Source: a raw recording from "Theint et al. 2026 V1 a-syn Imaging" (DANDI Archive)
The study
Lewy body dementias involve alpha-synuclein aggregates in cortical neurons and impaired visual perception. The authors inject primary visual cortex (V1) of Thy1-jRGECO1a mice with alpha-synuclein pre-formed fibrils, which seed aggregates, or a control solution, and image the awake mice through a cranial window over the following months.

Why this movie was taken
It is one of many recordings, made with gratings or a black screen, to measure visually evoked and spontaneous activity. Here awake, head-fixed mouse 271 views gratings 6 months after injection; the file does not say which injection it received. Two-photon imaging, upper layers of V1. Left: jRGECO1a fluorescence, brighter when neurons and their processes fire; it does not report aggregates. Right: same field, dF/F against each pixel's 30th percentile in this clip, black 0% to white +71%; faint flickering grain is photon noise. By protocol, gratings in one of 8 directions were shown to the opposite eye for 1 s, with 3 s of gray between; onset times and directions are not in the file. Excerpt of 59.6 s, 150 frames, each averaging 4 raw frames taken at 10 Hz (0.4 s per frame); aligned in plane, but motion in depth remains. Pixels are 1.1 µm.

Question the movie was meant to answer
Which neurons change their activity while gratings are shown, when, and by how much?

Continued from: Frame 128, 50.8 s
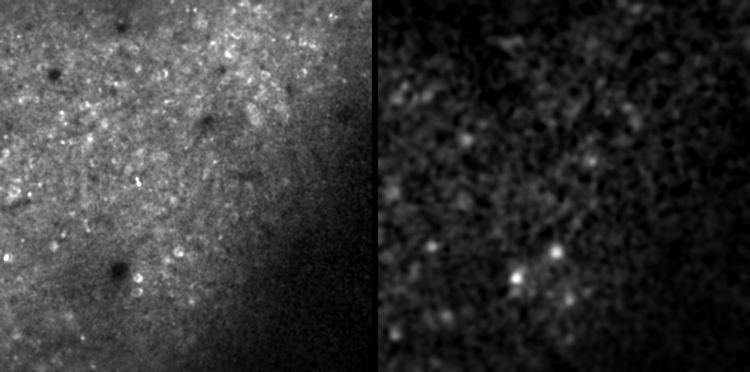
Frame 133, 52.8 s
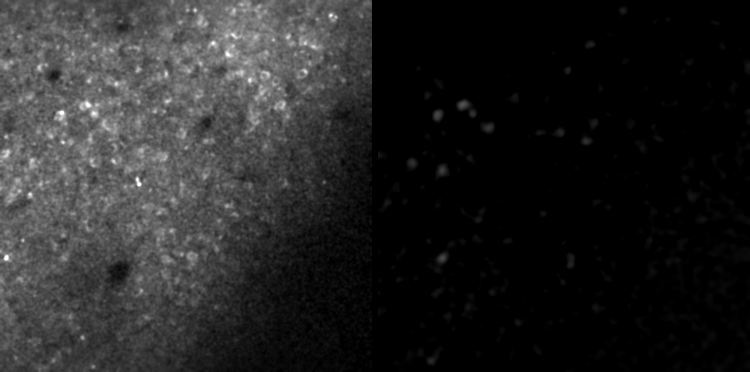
V1 neurons build one of the densest local responses so far, as upper-left cells join one after another. The two somata near the large lower vessel are nearly gone by 51.2 s, when a far-left neuron begins brightening. It reaches the top of the dF/F scale at 51.6 s, holds it at 52.0 s and is weaker by 52.4 s, probably after a spike burst.

Two adjacent upper-left somata switch on at 51.6 s. A third joins at 52.0 s and a fourth is strong by 52.4 s, all within about 65 µm, while a lower-left soma also flares. Shared input or local connections could recruit them, and their staggered onsets make refocusing alone unlikely. The neuropil rise at 52.0 s comes 4 s after that at 48.0 s, so a grating may drive it, but timing remains unproven.

At 52.8 s nearly all the tissue falls below baseline at once, while the same upper-left somata remain distinct and weakly up. The dim corner hardly changes from 52.4 s and the steady bright spots dim by only about 3%, so this is not simply a loss of collected light. Firing probably stopped across the network, and the sensor's short half-decay (0.11–0.18 s in such mice, PMC6181368) lets the signal follow within one frame.

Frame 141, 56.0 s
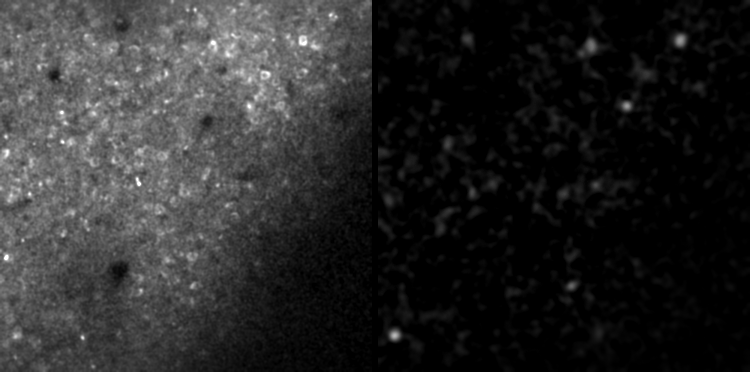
V1 neurons hand activity from the upper-left cluster to a left-of-center group, then to a few upper-right cells as the rest quiets. By 53.2 s the upper-left somata are near baseline and the neuropil has partly recovered. The dim corner brightens too, but this is the small, even light that recurs every 4 s, probably from the screen.

A few lower-left cells lead at 54.0 s. At 54.4 s the neuropil rises and a left-of-center neuron reaches the top of the dF/F scale. It stays strong at 54.8 s as three somata about 55–80 µm away, clustered within roughly 40 µm, flare. Shared input or local connections could recruit them; outlines across the field stay equally sharp, so this is probably real firing.

By 55.6 s only one of these remains weakly up. An upper-right neuron bursts at 55.2 s, holds the top of the scale at 55.6 s and weakens by 56.0 s as another, its ring visible beforehand, strengthens: probably real spiking.

The 54.4 s rise follows 50.8 s by 3.6 s, close to one cycle, whereas 56.0 s, one cycle after 52.0 s, lacks a broad rise. So the start of each wave keeps the 4 s rhythm better than its later crests.

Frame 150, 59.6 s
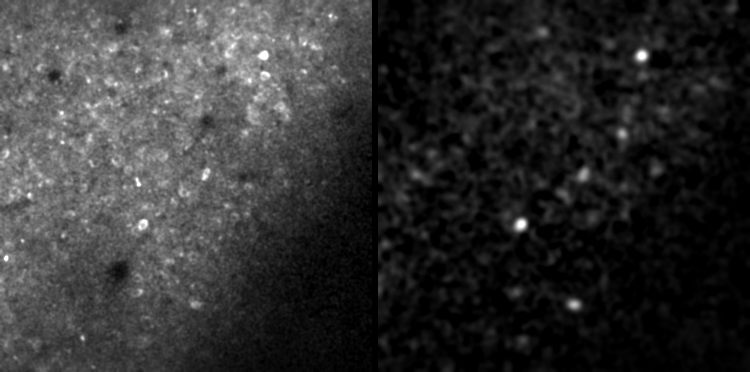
V1 neurons fire two strong bursts, fall nearly silent, then end the excerpt with a new scattered set that includes a returning cell. The neuron above and right of the large lower vessel bursts first, reaching the top of the dF/F scale at 56.4 s. It is still there at 56.8 s, when another neuron about 95 µm away, left of the vessel, flares for one frame and the neuropil is raised. Both have fallen to about a third or less of the scale by 57.2 s, as this fast sensor allows once spiking stops.

After the quiet at 57.6 s, three upper-left somata and a central one lead at 58.4 s. The neuron above the vessel is weakly up again then, reaches the top of the scale at 58.8 s, dips slightly and is back there at 59.6 s, probably through repeated firing. An upper-right soma bursts by 59.2 s and stays high; its neighbour's ring was already visible, supporting real spiking there.

Activity returns at 58.0–58.4 s, about 4 s after 54.4 s, while the 56.8 s rise falls between. A stimulus-locked rhythm and spontaneous firing therefore probably overlap here, and without onset times single bursts cannot be assigned to either.

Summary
V1's upper-layer neurons represent input by brief, sparse firing: spikes admit calcium, jRGECO1a brightens, and the signal falls quickly, halving in 0.11–0.18 s in Thy1-jRGECO1a mice (PMC6181368). Over 59.6 s small groups took turns against a mostly quiet network. Of about 129 somata that lit up at some point, a median of four and at most 15 were clearly active at once, and most responses lasted 0.4–0.8 s. Strong bursts reached the top of the dF/F scale in about a third of the 0.4 s frames, up to four cells together (35.6 and 52.4 s). Some cells persisted or returned, probably through continued spiking; the neuron above and right of the large lower vessel was strong at 16.4, 24.4, 28.8, 56.4–56.8 and 58.8–59.6 s.

The neuropil rose and sank with them, with widespread responses near 4.0, 11.2–12.0, 19.2, 27.6, 34.4–35.6, 42.4 and 52.0 s, and near-silent spells near 10.4, 26.4, 43.2 and 50.0 s. In the silent spells cell outlines stayed distinct and the steady bright spots dimmed little, so these swings are probably mostly calcium; slight focus shifts (near 16.4–18.4 s) and stray light add a little.

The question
Partly. The movie shows which neurons changed, when (to 0.4 s) and roughly how much: the strongest reached +71% or more, where the display clips.

It also shows that the population follows the stimulus cycle. A faint, even light, probably from the screen, comes on once every 4.0 s in all 15 cycles (0.8–1.2 s, 4.8–5.2 s and so on to 56.8–57.2 s). Active somata average about 2 per frame from the end of this light until about 0.8 s after it, and about 5 during the rest of the cycle. A black-screen recording of the same mouse shows no such rhythm. So visual stimulation probably times much of the activity.

It does not show which part of the cycle is the grating, so responses to onset, offset and gray cannot be told apart, nor tuning measured. Activity outside the rhythm, as at 29.6 and 56.8 s, may be spontaneous. Arousal and locomotion were not recorded here, and nothing can be attributed to alpha-synuclein.

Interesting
1. Most cycle-locked neurons fire from about 1.2 s after the light ends until it returns, but a smaller set, several near the field's edges, peaks in the quiet phase. They may prefer different stimulus phases, such as onset versus offset, or the majority may be suppressed. Confidence is high in the rhythm, low on cause. Test with recorded onset times and directions.

2. Two neurons about 90 µm apart, one above and right of the large vessel and one nearer the center, rose together repeatedly (16.4, 24.4, 28.4–28.8, 56.4–56.8, 58.8–59.6 s). Their correlation, 0.58, exceeds 99.9% of other pairs. They may share tuning or belong to one ensemble. Confidence is moderate, since focus shifts may contribute. By contrast, the upper-left cluster of 51.6–52.4 s did not fire together at other times. Test with trial-by-trial correlations and depth-motion correction.

3. The small, very bright spots stayed bright with little dF/F, even as cells around them fired. They may be sensor in lysosomes, known in these mice (PMC6181368), or autofluorescent lipofuscin. Confidence is high that they are steady, low on identity. Test with spectral imaging, unlabelled littermates, and LAMP1 and phospho-synuclein staining.

